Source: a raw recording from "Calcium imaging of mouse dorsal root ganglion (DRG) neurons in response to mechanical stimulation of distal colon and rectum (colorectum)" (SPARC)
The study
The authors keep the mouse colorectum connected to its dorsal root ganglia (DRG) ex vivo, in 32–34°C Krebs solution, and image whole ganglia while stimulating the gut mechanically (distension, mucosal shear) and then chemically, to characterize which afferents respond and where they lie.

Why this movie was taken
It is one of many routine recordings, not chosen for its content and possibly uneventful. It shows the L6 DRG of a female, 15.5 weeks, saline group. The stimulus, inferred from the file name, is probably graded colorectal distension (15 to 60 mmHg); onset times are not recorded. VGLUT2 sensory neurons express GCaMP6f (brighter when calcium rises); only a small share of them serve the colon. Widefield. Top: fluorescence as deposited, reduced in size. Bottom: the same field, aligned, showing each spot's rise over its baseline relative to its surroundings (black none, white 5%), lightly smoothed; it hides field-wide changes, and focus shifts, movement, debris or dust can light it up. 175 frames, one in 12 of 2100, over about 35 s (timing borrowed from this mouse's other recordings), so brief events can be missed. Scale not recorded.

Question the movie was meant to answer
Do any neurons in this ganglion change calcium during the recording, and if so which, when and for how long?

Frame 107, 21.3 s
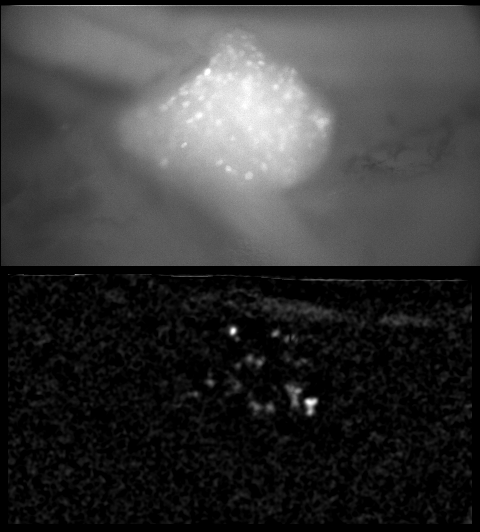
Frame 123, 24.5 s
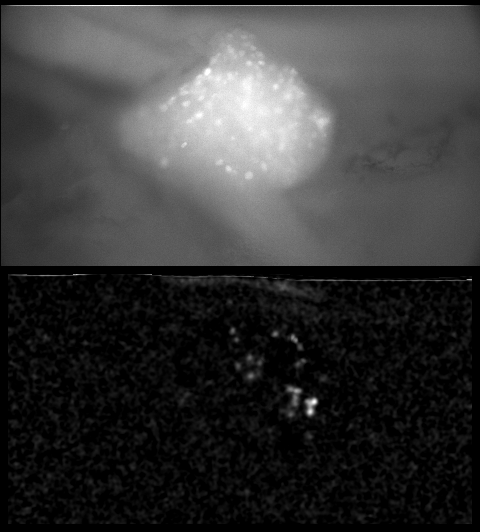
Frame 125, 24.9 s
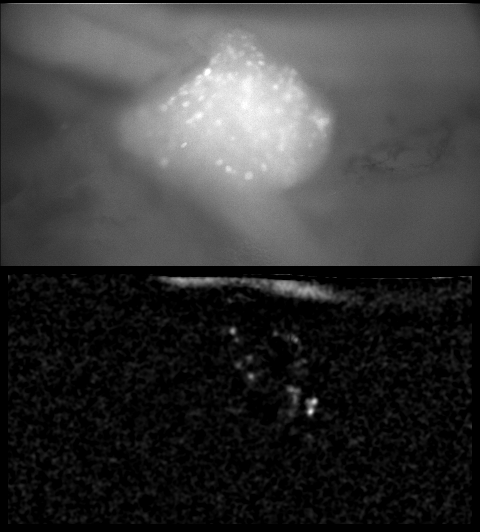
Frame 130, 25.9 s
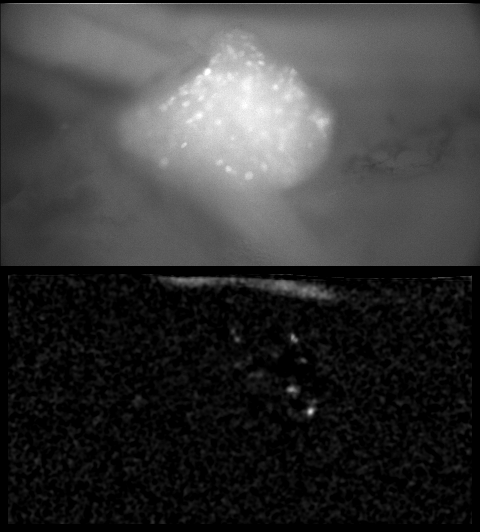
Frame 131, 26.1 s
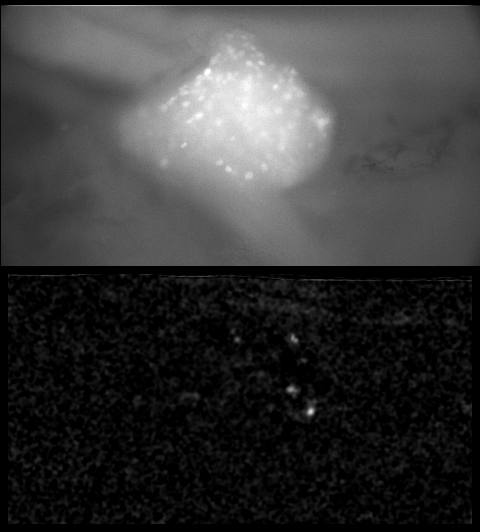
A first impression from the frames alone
One soma switches on with the third stretch and stays raised for 15 s, ignoring two releases and a new pull. Frames: it is about 1% above rest at 18.3 to 19.5 s, rises with its two neighbours at about 20 s, then stays compact near 7% at 25.9, 26.1, 33 and 35 s, while the neighbours switch off and on. It was low at 18.3 to 19.5 s in the same returned position, so lateral position is not the cause. Knowledge: GCaMP6f decays within a second or so after spiking stops, so a plateau this long needs continued calcium entry, impaired clearance or an artefact. Inference: after-discharge or a sustained calcium plateau triggered by a noxious-range stretch would be a possible single-cell form of sensitization. Slow depth drift at this soma is the main rival.

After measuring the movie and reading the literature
One sensory neuron turns on and stays on
In one of three stretch recordings of one ganglion, a sensory neuron brightened over about three seconds near the start of the third gut stretch and stayed bright to the end, but it did not react in the other two recordings, so a lasting reaction to stretch is not shown and a bout of its own activity is somewhat more likely.

What cannot be tested comes first: spikes, drug block, a calcium-insensitive channel and a no-stimulus recording are all missing, so the cause of this event stays open.

The ganglion shifts four times for about 5 s each, matching the laboratory's 5-s steps of 15 to 60 mmHg; the pressure of each pull is inferred. Two adjacent somata low on the right follow pulls three and four and relax between them. A third, just below, does not relax. It is the only one of 54 fluctuating spots in this movie to step up at pull three and stay up.

In raw fluorescence it gains about 5%, from frame 96-97 over about 3 s, and holds through release, pull four and final release with no decay over 13 s. The first reader's observation is right except for the amplitude. Its integrated light nearly triples at constant width, the difference image is one positive spot, and ganglion sharpness hardly changes. The panel's alignment, baseline and smoothing did not produce it, since it is in the raw panel; reduction in size and keeping one frame in 12 cannot create a 13-s step, but do hide spikes. A depth shift of this soma alone is not excluded.

The link to stretch is weak. The soma had risen slightly before, once between pulls. In two other distension recordings it does not respond (0 of 2) although its neighbours do, and an added 5% step would have been seen. This is not decisive: ordinary evoked spots also fail to repeat in 14 of 40 tests. On the other side, its onset is within about 0.5 s of a pull, and one cell in another recording (1 of 26 spots; 0 of 30 in the third) ramped by 10% during its third pull and stayed up; it did not repeat either. Evidence for ongoing activity under shear rests on a single compact spot, and when the shear began is unknown; a second spot was withdrawn as possible movement.

The indicator recovers from a spike in about 1.3 s and spikes fuse near 4 Hz in most cells, so steady firing is enough to explain a plateau; a special calcium mechanism is not required. Ongoing activity of DRG neurons is known from calcium imaging, including about 10% of neurons in control mice (PMC11017743). The parts of the source paper I read do not report a cell that stays on.

Conclusion: a real sustained rise in one cell, seen; ongoing firing, inferred, about 55%; stretch-triggered persistence about 30%. The full-rate stack, recording order and nerve block would decide.

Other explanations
1. Stretch-triggered persistent discharge or one-off recruitment (about 30%). For: near-coincident onset with the third pull (probably 45 mmHg); a second cell of the same form in lyr3_2. Against: 0 of 4 repeats for the two cells; no added response to pull 4; earlier off-pull rise. Recording order and focal layer differ and could hide a repeat, although the resting spot is visible and the neighbours respond in the other layers.

2. Calcium overload or failed clearance in one soma (about 6%). For: smooth plateau without decay. Against: ordinary contrast in the other four recordings, unless this movie came last.

3. Focus drift, movement or debris (about 7%). Against: constant width with nearly tripled flux, single-signed difference image, no change when the field shifts back. For: the static-spot range reaches +3.7 to +3.9%, close to this soma's +4.0 to +4.5, though that set was not cleared of active cells; a depth move of this soma alone cannot be excluded.

4. Spill from the two neighbours: excluded, as both fall while it stays high.

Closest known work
Nearest: PMC11017743 (passages opened), spontaneous activity in DRG neurons by in vivo GCaMP6s, about 10% of neurons called active in control mice and 31.5% after CFA, with lidocaine on the nerve to reveal true baseline. Same: ongoing calcium elevation in DRG somata. Differs: L4 in vivo, no gut stretch. Left as new: only the timing of one onset near a gut stretch, in one cell.
PMC6513768 (passages opened): same lab's ex vivo colorectum-DRG study; return to baseline in 1-2 s, summation above 0.5 Hz; no persistent cell in the passages read.
PMC7991386 (opened): source method paper.
PMC3791392 (passages opened): maintained calcium discharge in rectal afferent endings while stretch is held; not after release.
PMC6288476 (passages opened): review of colorectal afferent classes; no match.
Ten searches showed no title or abstract reporting a colorectal afferent soma that stays on after a distension step; papers not opened may contain it.

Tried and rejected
Bottom panel alone: its baseline and smoothing reduce the earlier small rises; replaced by raw traces. Focus drift: rejected as main cause. Neighbour spill: rejected. Lost sensitivity in other movies: rejected by adding a 5% spot. (70,292) as evidence of ongoing activity: withdrawn, two-signed difference image. General step-up detector: also flags pull-locked cells (main: 5 spots held at least 8 s, including 135,294, which follows every pull), so its counts are not used as rates. Coincidence of both persistent cells with pull 3: not a statistic, since the final detector looks only there. One script failed on array size.

